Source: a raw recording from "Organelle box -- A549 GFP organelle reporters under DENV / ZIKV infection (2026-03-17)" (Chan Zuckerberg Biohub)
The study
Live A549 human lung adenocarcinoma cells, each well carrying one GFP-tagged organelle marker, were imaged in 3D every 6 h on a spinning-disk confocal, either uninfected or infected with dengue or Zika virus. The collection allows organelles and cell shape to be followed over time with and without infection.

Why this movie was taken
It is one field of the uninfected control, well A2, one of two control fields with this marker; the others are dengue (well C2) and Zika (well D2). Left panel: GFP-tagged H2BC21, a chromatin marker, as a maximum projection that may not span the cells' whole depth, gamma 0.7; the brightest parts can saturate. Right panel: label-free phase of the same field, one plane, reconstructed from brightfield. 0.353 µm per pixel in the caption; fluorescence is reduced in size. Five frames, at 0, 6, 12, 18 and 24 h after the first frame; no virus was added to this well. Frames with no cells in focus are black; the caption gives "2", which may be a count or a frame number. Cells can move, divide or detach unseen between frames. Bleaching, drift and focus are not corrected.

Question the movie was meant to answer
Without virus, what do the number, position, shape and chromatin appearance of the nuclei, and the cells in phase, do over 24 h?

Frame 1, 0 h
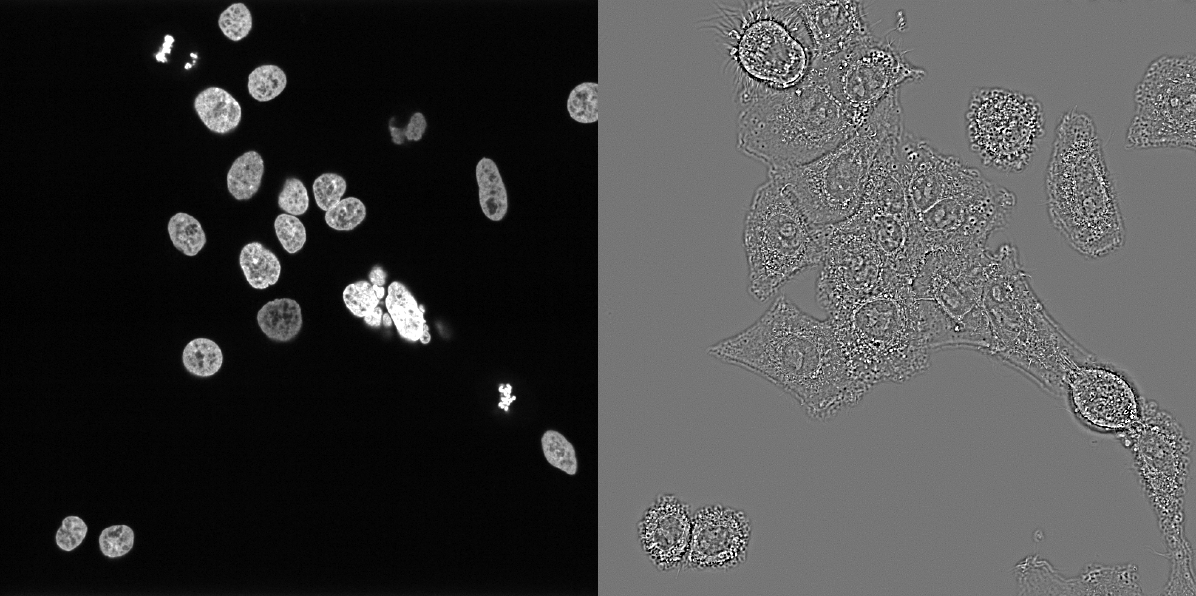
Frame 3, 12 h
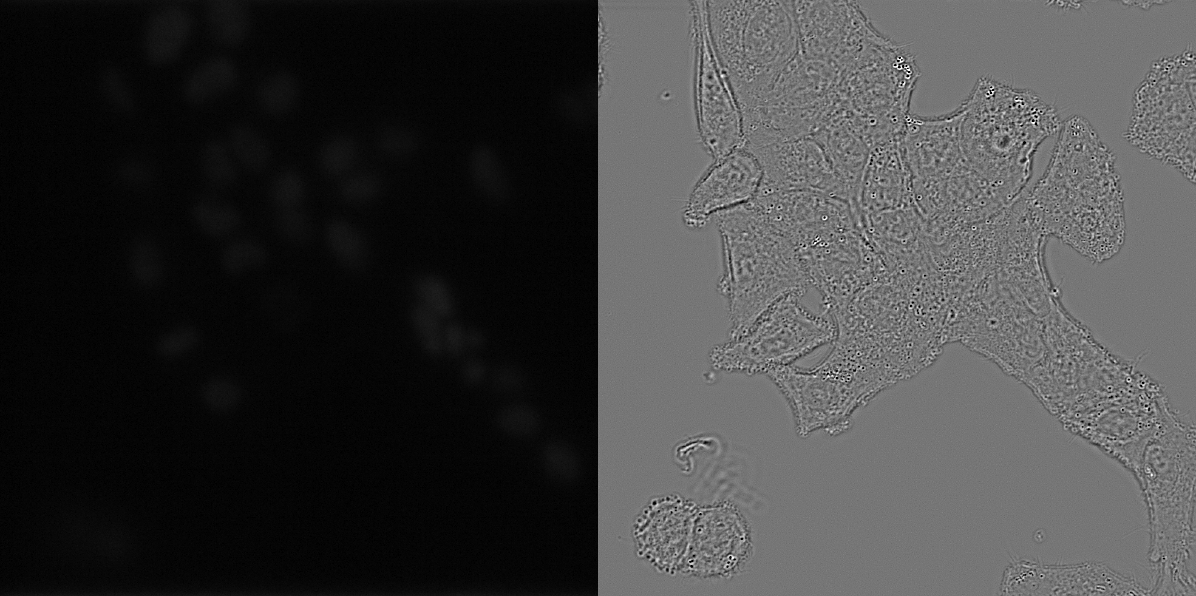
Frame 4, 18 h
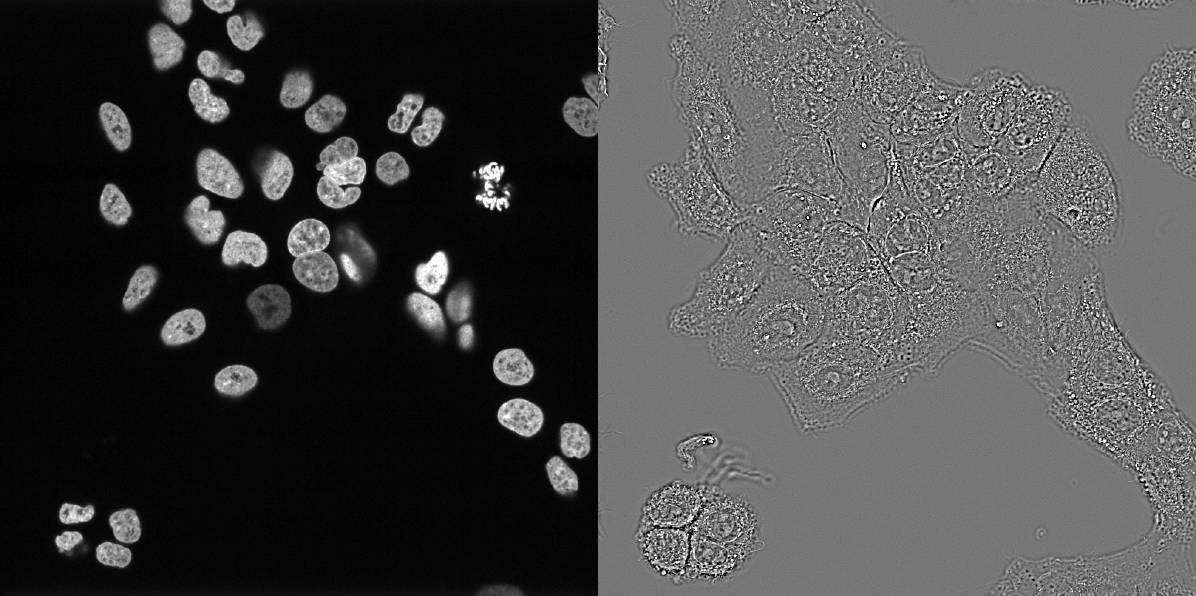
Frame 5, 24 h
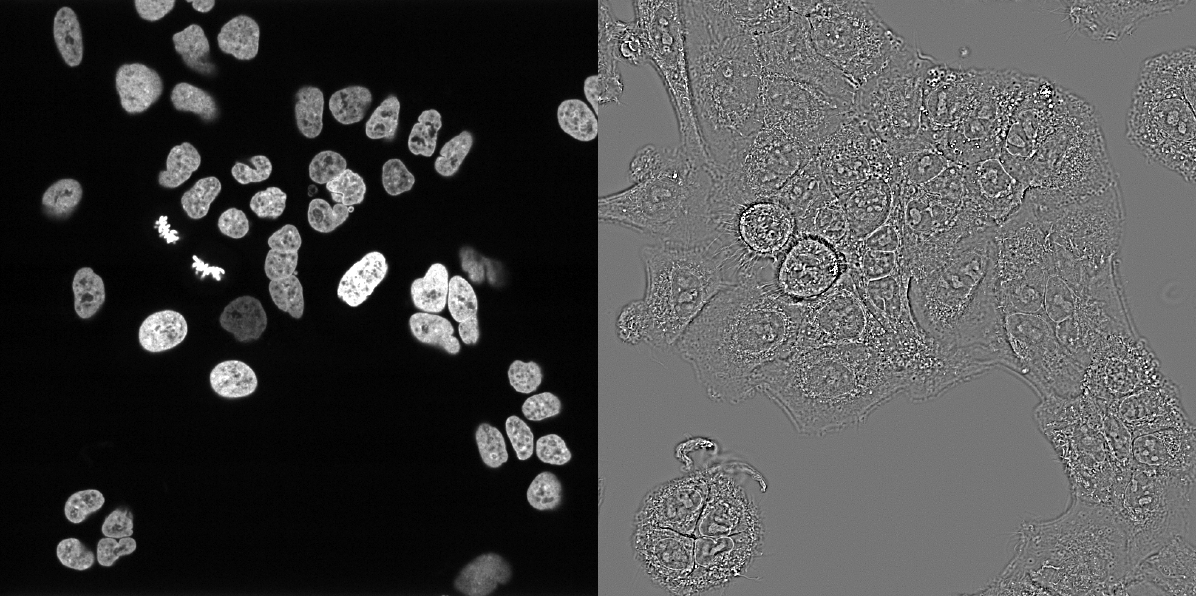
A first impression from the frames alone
Adjoining cells divide in one local burst, as a patch of six neighbours. Four large nuclei at 18 h are replaced by about eight smaller ones at 24 h, and the two indented nuclei next to them are the likely precursors of the two touching metaphases. So a contiguous patch of about six cells seems to divide or enter mitosis within about 6 h, while the dim nucleus and the two lower-edge nuclei beside it do not. With a cycle near a day, only about a quarter to a third of unrelated cells should divide in such a window. A shared ancestor with inherited cycle timing is the simplest inference. Local release of growth control, stretch-triggered division or post hoc choice of the patch are alternatives. It extends the sister-pair idea to a possible clone-sized domain.

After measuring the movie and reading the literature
Three neighbouring cell pairs divide close together
In one uninfected field, about six neighbouring lung cancer cells divided or entered mitosis between two images taken six hours apart; they can be read as three sister pairs dividing together, but no lineage was tracked to prove it.

Limits first. Kinship, cause and the order of divisions within the gap are untested: there are no lineages, frame 2 is black, and a blind count of concordant sister pairs was not made. This is one patch in one field.

What is seen. Between 18 and 24 h, four large nuclei in the centre of the uninfected island are replaced by eight nuclei about two-thirds their area, and where two indented nuclei stood there are two touching metaphases. The tail pair shrinks similarly when two nuclei become four, while the lower-edge and left-edge nuclei that did not divide grow. Neighbouring groups did not lose nuclei; the upper row gained one that I cannot explain. The first reader's description therefore holds, within about one cell. Maximum projection could alter the count by about one, but not create the metaphases, which phase confirms.

What it may mean. In this gap 8 of 41 nuclei divide or enter mitosis, 6 in the patch and 2 in the tail. All eight can be placed in adjacent pairs. The tail pair's mother was probably the metaphase seen there at 0 h; one patch pair was already two small touching nuclei at 0 h, and the other two pairs seem to come from one large nucleus each. If these are sisters, the six cells are three events, not six.

Shuffling single cells gives p about 0.01 for the patch; shuffling whole pairs gives 0.04 to 0.56 over neighbourhood sizes, about 0.1 at size six. So sister pairs are sufficient. They are not proven, because pairing neighbours would also absorb clustering from another cause. Several values are borderline: 0.044 to 0.052 at size seven, 0.054 for the tightness of three pairs, and 0.054 for nearest neighbours among completed divisions, although a scan of those same divisions gives 0.46. All are uncorrected for choosing the patch afterwards. A clone-sized group is therefore neither shown nor excluded.

Elsewhere. A touching pair divides in the same gap in 2 of 5 other movies, but one ZIKV_4 pair is out of step. I recognised a second six-cell patch in 0 of 5. Count jumps as large occur in all five, migration included.

In print. The record has no paper. Sister and cousin correlation of cycle time is established, and the nearest paper finds proximity does not explain similar sister fates (also). A control A549 doubling time of 19 h allows two divisions within a day. I found no mapped dividing patch in A549.

Verdict. A real event, probably ordinary sister synchrony seen in space; the shared-ancestor claim remains open.

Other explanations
1. Clone-sized group with shared timing beyond sisters (about 18%, untested). For: the borderline pair-level values above; small nuclei of one pair and large nuclei of the other two precursors at 0 h would fit rough synchrony a cycle earlier; cousin correlations are published. Against: the patch traces to four separate nuclei at 0 h and no common ancestor is filmed.
2. Local trigger such as stretch, crowding release or a diffusible signal (about 10%, untested; the pair shuffle cannot separate it from kinship). For: adjacency. Against: 2 of the 8 events are in the distant tail and the dim nucleus beside the patch did not divide.
3. Chance among unrelated cells, helped by post hoc choice of patch and window (about 6%). Against: cell-level p about 0.01, and 0.001-0.07 over neighbourhood sizes; none is corrected for the choice.
4. Miscounting, nuclei from out of focus, or migration into the patch (about 6%). For: one unexplained nucleus in the upper row, 6 h gaps, shifting nuclei. Against: size fall as in the tail pair, no neighbouring group lost nuclei, two clear metaphases.

Projection: a maximum projection that may not span the cells can hide, merge or reveal nuclei and could alter the count by about one; display at reduced size with gamma and saturation affects intensity and apparent area. None of these would make two metaphases, which phase independently confirms. No averaging is involved; the 5-frame sampling hides the order of divisions within the gap, so 'burst' means only 'within 6 h'.

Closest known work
Nearest: PMC6299096 (passages opened), colon cancer lineages. Inter-mitotic times correlate in sisters (0.73, 80 pairs) and cousins (0.34, 46 pairs); unrelated cells at similar distances are not as alike in fate. Same: kinship rather than proximity. Differs: true lineages and another cell line.
- PMC7018508 (passages opened): cycle lengths correlate up to second cousins in neuroblastoma and mouse stem cells; spatial inhomogeneity tested and not the cause.
- PMC13473582 (passages opened): clonal bone marrow stromal colonies divide in synchronised steps needing kin correlations; known single-cell origin.
- PMC6039982 (passages opened): A549 tracking with a toxin; control doubling time 19 h; sisters alike in death mode and sub-tree size. No spatial clustering of mitoses in the passages read.
- PMC12271079 (seen in search only): modelling of lineage cycle-duration correlations.
Left as new: at most one unlineaged example of adjacent pairs dividing in the same 6 h gap in an A549 island.

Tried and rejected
- Needed but not run: pairing nuclei blind to outcome and counting concordant and discordant sister pairs in all fields (call limit). Not possible with these data: lineages, order of divisions within 6 h, sisters that moved apart against unrelated neighbours.
- Integrated GFP as a DNA measure: rejected; the dim and lower-edge nuclei brightened 1.8x in sum from 18 to 24 h, others did not.
- Automatic segmentation of frame 3: failed, background edges became objects; positions read by eye.
- Local count scan in six movies: finds the patch, but also finds comparable jumps in all 5 others (for example 4 to 7, 4 to 9, 5 to 11), which include migration; so the jump alone is not distinctive.
- Two adjacent bright bodies in DENV_5 at 18 h: daughters of one division or abnormal nuclei, not counted.
- Searches for spatial clustering of mitoses in culture found nothing directly matching.

